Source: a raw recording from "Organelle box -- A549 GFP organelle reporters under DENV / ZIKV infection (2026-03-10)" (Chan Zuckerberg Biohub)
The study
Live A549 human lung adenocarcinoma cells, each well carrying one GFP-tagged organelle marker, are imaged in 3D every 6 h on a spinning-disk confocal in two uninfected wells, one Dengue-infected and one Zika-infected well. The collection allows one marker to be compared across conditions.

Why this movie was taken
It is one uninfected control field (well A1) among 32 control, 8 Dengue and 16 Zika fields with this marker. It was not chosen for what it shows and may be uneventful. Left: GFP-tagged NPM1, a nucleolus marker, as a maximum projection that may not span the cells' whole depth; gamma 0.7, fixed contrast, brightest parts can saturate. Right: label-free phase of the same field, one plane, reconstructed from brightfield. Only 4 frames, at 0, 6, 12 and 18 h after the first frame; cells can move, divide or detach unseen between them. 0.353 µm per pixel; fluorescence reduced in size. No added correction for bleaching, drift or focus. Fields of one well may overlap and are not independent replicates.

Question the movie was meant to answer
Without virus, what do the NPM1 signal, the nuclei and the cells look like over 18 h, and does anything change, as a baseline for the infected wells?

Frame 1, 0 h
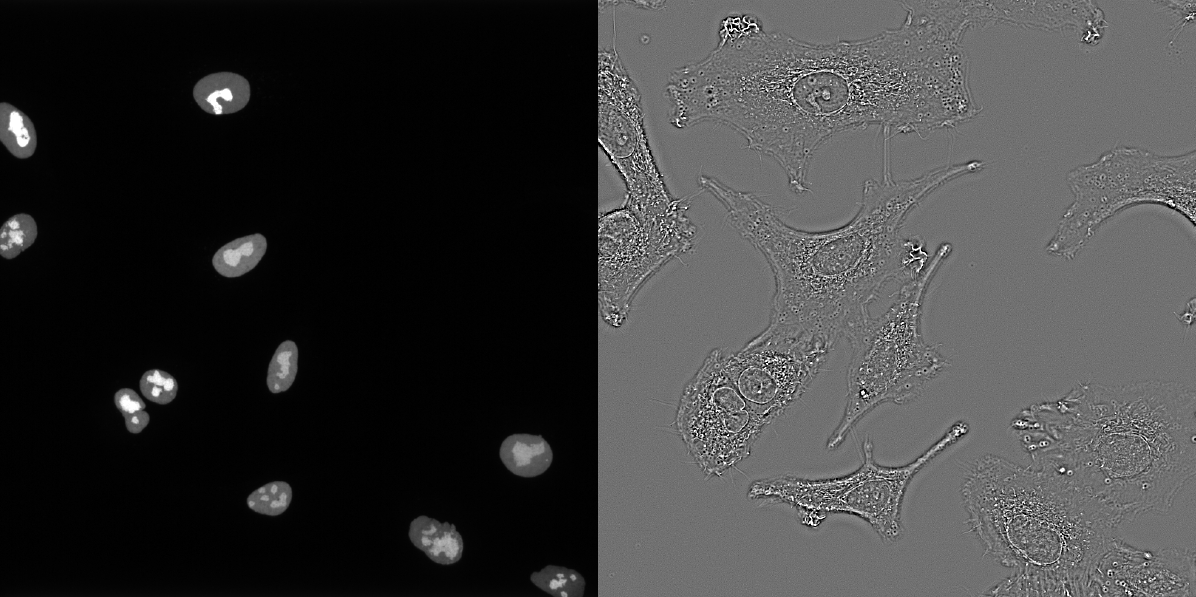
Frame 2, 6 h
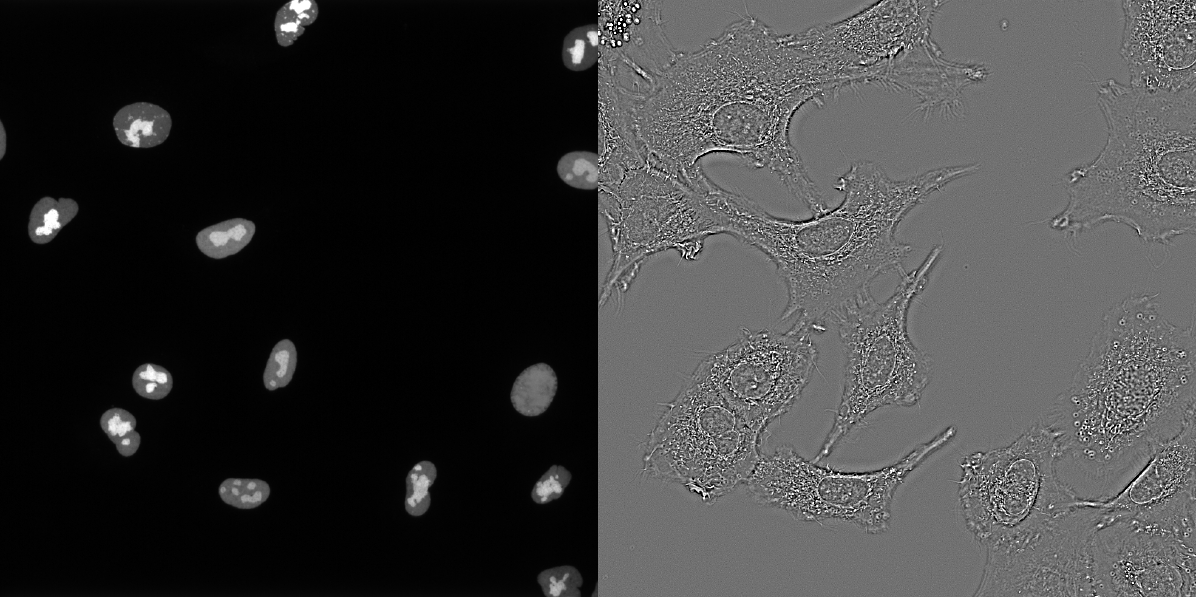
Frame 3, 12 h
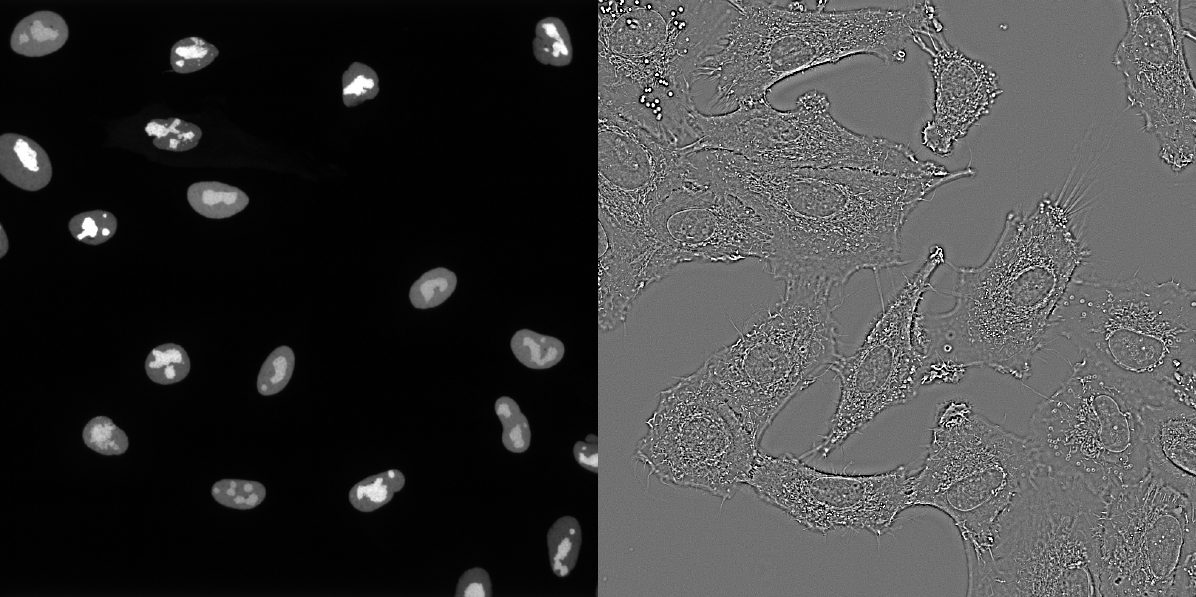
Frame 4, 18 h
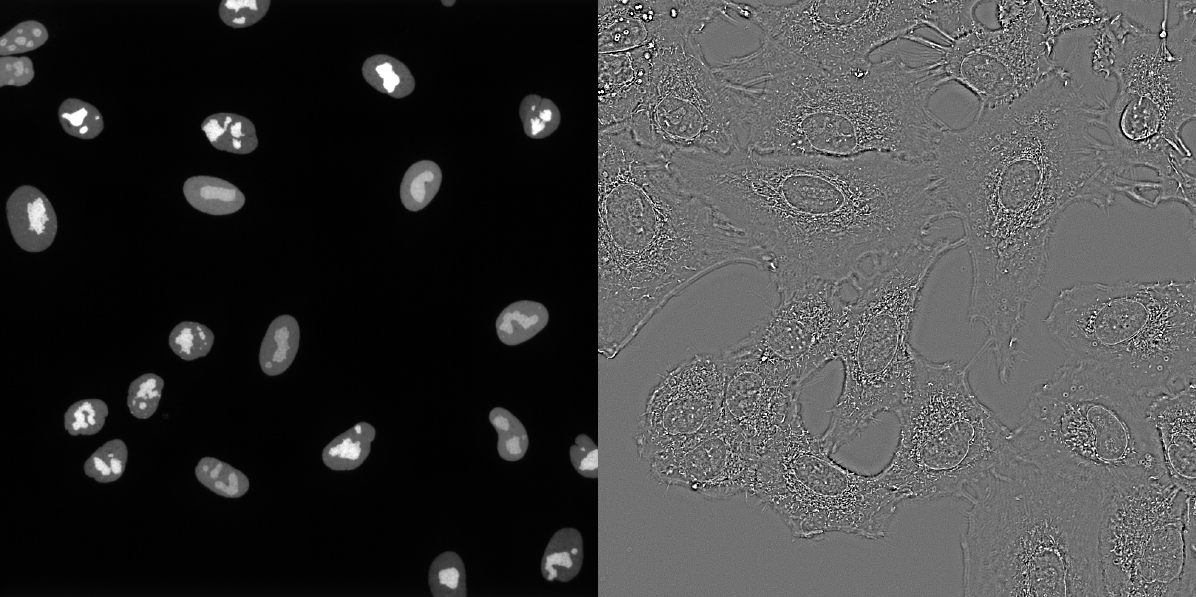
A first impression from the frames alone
Large nuclei repeat the same change: a saturated nucleolus becomes less bright and ragged while fine NPM1 foci appear in the nucleoplasm. Seen: the upper nucleus has a saturated nucleolus at 0 h and a ragged, unsaturated one with scattered foci at 6 h. The left-edge nucleus goes from a compact saturated body at 12 h to a ragged, dimmer one with fine foci at 18 h. Both are among the largest nuclei in the field. Inference: this may be a defined late-interphase or early mitotic-entry step in which NPM1 leaves the nucleolus into small condensates, before the uniform state seen in the dispersed nucleus. If so, it would be a label-only predictor of division. Transient stress or partial Pol I inhibition could also do it, and the second cell's fate is not filmed.

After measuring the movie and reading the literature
Fine NPM1 specks often appear before division
In four films of uninfected lung cancer cells, 7 of 8 large single nuclei that showed tiny specks of the nucleolar protein NPM1 were judged to have been replaced by two nuclei six hours later, although divisions themselves went mostly unseen and specks also appear just after division.

Untested first: there is no DNA or cell-cycle marker, no fast imaging and no independent reader, so stage and cause remain inference.

NPM1 builds the outer, granular part of the nucleolus. The first reader saw two large nuclei whose bright nucleolus dimmed and became ragged while fine specks appeared outside it.

The change is real, and clear in one of the two. In the upper nucleus foci rise from 0 to 15, nucleolar brightness falls to 0.79 of its start and nucleolar area grows 1.31-fold, while the horseshoe outline persists. The left nucleus follows weakly: 0 to 5 foci, one strong. In 33 hand-picked persisting pairs the later frame never exceeded 2 foci. Dimming by itself lies at the edge of ordinary variation, and projection or clipping could add to it; they are unlikely to create foci in one nucleus only.

It repeats in 3 of 3 other uninfected movies. Eight large, single, haze-free nuclei with at least four foci pass a fixed rule in the four fields; by eye 7 of 8 were replaced by two nuclei, one caught in telophase. The exception is probably a recent daughter. By eye 5 of 24 large nuclei with 0-1 foci divided or entered mitosis. A mechanical test of whether the mother is gone, blind to foci, gives 7/8 against 7/25 (p=0.005; 0.003-0.021 over settings), but finds only 5 of 8 known divisions. An earlier linker showed no effect (1/8 against 2/32) and missed visible pairs, so I retuned it; the retuned one checks. Among nuclei of at least 1990 px, 6/6 against 2/5 is only suggestive. Size is therefore not ruled out. The two infected fields show no link at three or more foci.

So foci preceding division is supported in these four fields. Other parts of the reading are not. The nucleolar share of NPM1 hardly changes and nucleoplasm dims, so bulk escape is not shown, though clipping may hide some. Foci are also abundant just after division, as known telophase reassembly predicts (PMC9106583). The dispersed nucleus had one focus six hours earlier, so a path from foci to uniform signal is not established. Stress fits less well but was not measured.

The record reports none of this. The nearest paper opened, PMC8823707, shows NPM1 leaving chromatin in earliest prophase before visible nucleolar change, and asks where these proteins go next. What remains new is seeing foci beside a still-present nucleolus in living, unsynchronised human cells; the search covered open papers and selected passages only. A blinded count over all 32 control fields, then fast imaging with a DNA or FUCCI marker, would decide.

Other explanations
1. Early G1 reassembly foci: daughters carry up to 24 foci, usually small, paired and with cytoplasmic haze. One older daughter still passed my rule. About 8% for the two targets, which are large, single, haze-free and keep their nucleolar shape; a real limit on using foci as a predictor.
2. Large nucleus or S phase, unrelated to division: large nuclei divide more, and the size-matched test is only suggestive. About 12% for the upper, 25% for the left.
3. Transient nucleolar stress or partial Pol I inhibition. Against: untreated cells, normal neighbours, no rise in nucleoplasmic NPM1, no compact rounding, later replacement by two nuclei. No stress marker, so not excluded. About 10%.
4. Flattening and growth thin the nucleolus. Probably contributes to the dimming; small nuclei without foci, e.g. main (151,381) to (167,363), also grow and dim. Does not explain foci.
5. Projection, saturation or focus artefact for the foci: below 5%.

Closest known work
Nearest: PMC8823707 (opened by search terms). Same: NPM1 and partners move off chromatin in earliest prophase, before nucleolar change is visible by microscopy. Differs: synchronised chicken DT40 cells, chromatin proteomics; the passages returned call the location of these proteins between earliest and late prophase an open question. What is left as new: NPM1 foci beside a still-present nucleolus in unsynchronised human cells that are then replaced by two nuclei.
PMC9106583 (opened by search terms): mitotic phosphorylation weakens NPM1 phase separation; NPM1 forms many small loci in telophase that fuse in early G1. Passages seen describe diffusion at prophase, not foci beside a nucleolus.
PMC6322364 (opened by search terms): nuclear TIAR/CDK1 granules specific to late G2 and prophase, mainly under replication stress; NPM1 not in the passages returned.
PMC4032110 (opened): nucleolar proteins including B23 reach the chromosome periphery at prophase to prometaphase.
PMC10723795 (opened): drug-induced nucleolar stress and NPM1-GFP dynamics; no link to division in the passages returned.
PMC7397901 (opened): perichromosomal relocation; no matching passage.
PMC5128728 (abstract only): periphery forms after nucleolar disassembly in late prophase.

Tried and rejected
Foci alone as predictor: rejected; early G1 daughters score highest.
Bulk NPM1 escape: not supported by nucleolar share in five sequences (0.48-0.50, 0.55-0.51, 0.53-0.52, 0.68-0.68, 0.63-0.68).
Seven of seven, as first tallied: corrected to 7 of 8 after listing every nucleus passing the rule. Two more objects were excluded: other2 f2 (131,185) for cytoplasmic haze, other3 f2 (130,40) as two merged nuclei.
First linker: 1/8 v 2/32, p=0.50; at nf>=2, 2/17 v 2/32, p=0.60. Failed on visible pairs, so not evidence either way.
Infected fields, same linker, 3 or more foci: 2/8 v 3/23, p=0.58; one nucleus became fragments, and frame 2 of other6 is dim overall.
Foci required before division: no; nuclei with 0 foci, e.g. other2 f3 (291,169) and main f3 (39,33), were replaced by pairs, and smaller mothers such as main f3 (104,436) had 2.
Foci always precede the uniform state: not supported; the nucleus dispersed at 6 h had 1 focus at 0 h.
GFP conservation to pair mother and daughters: unreliable (638 v 518+511; 514 v 490+405).

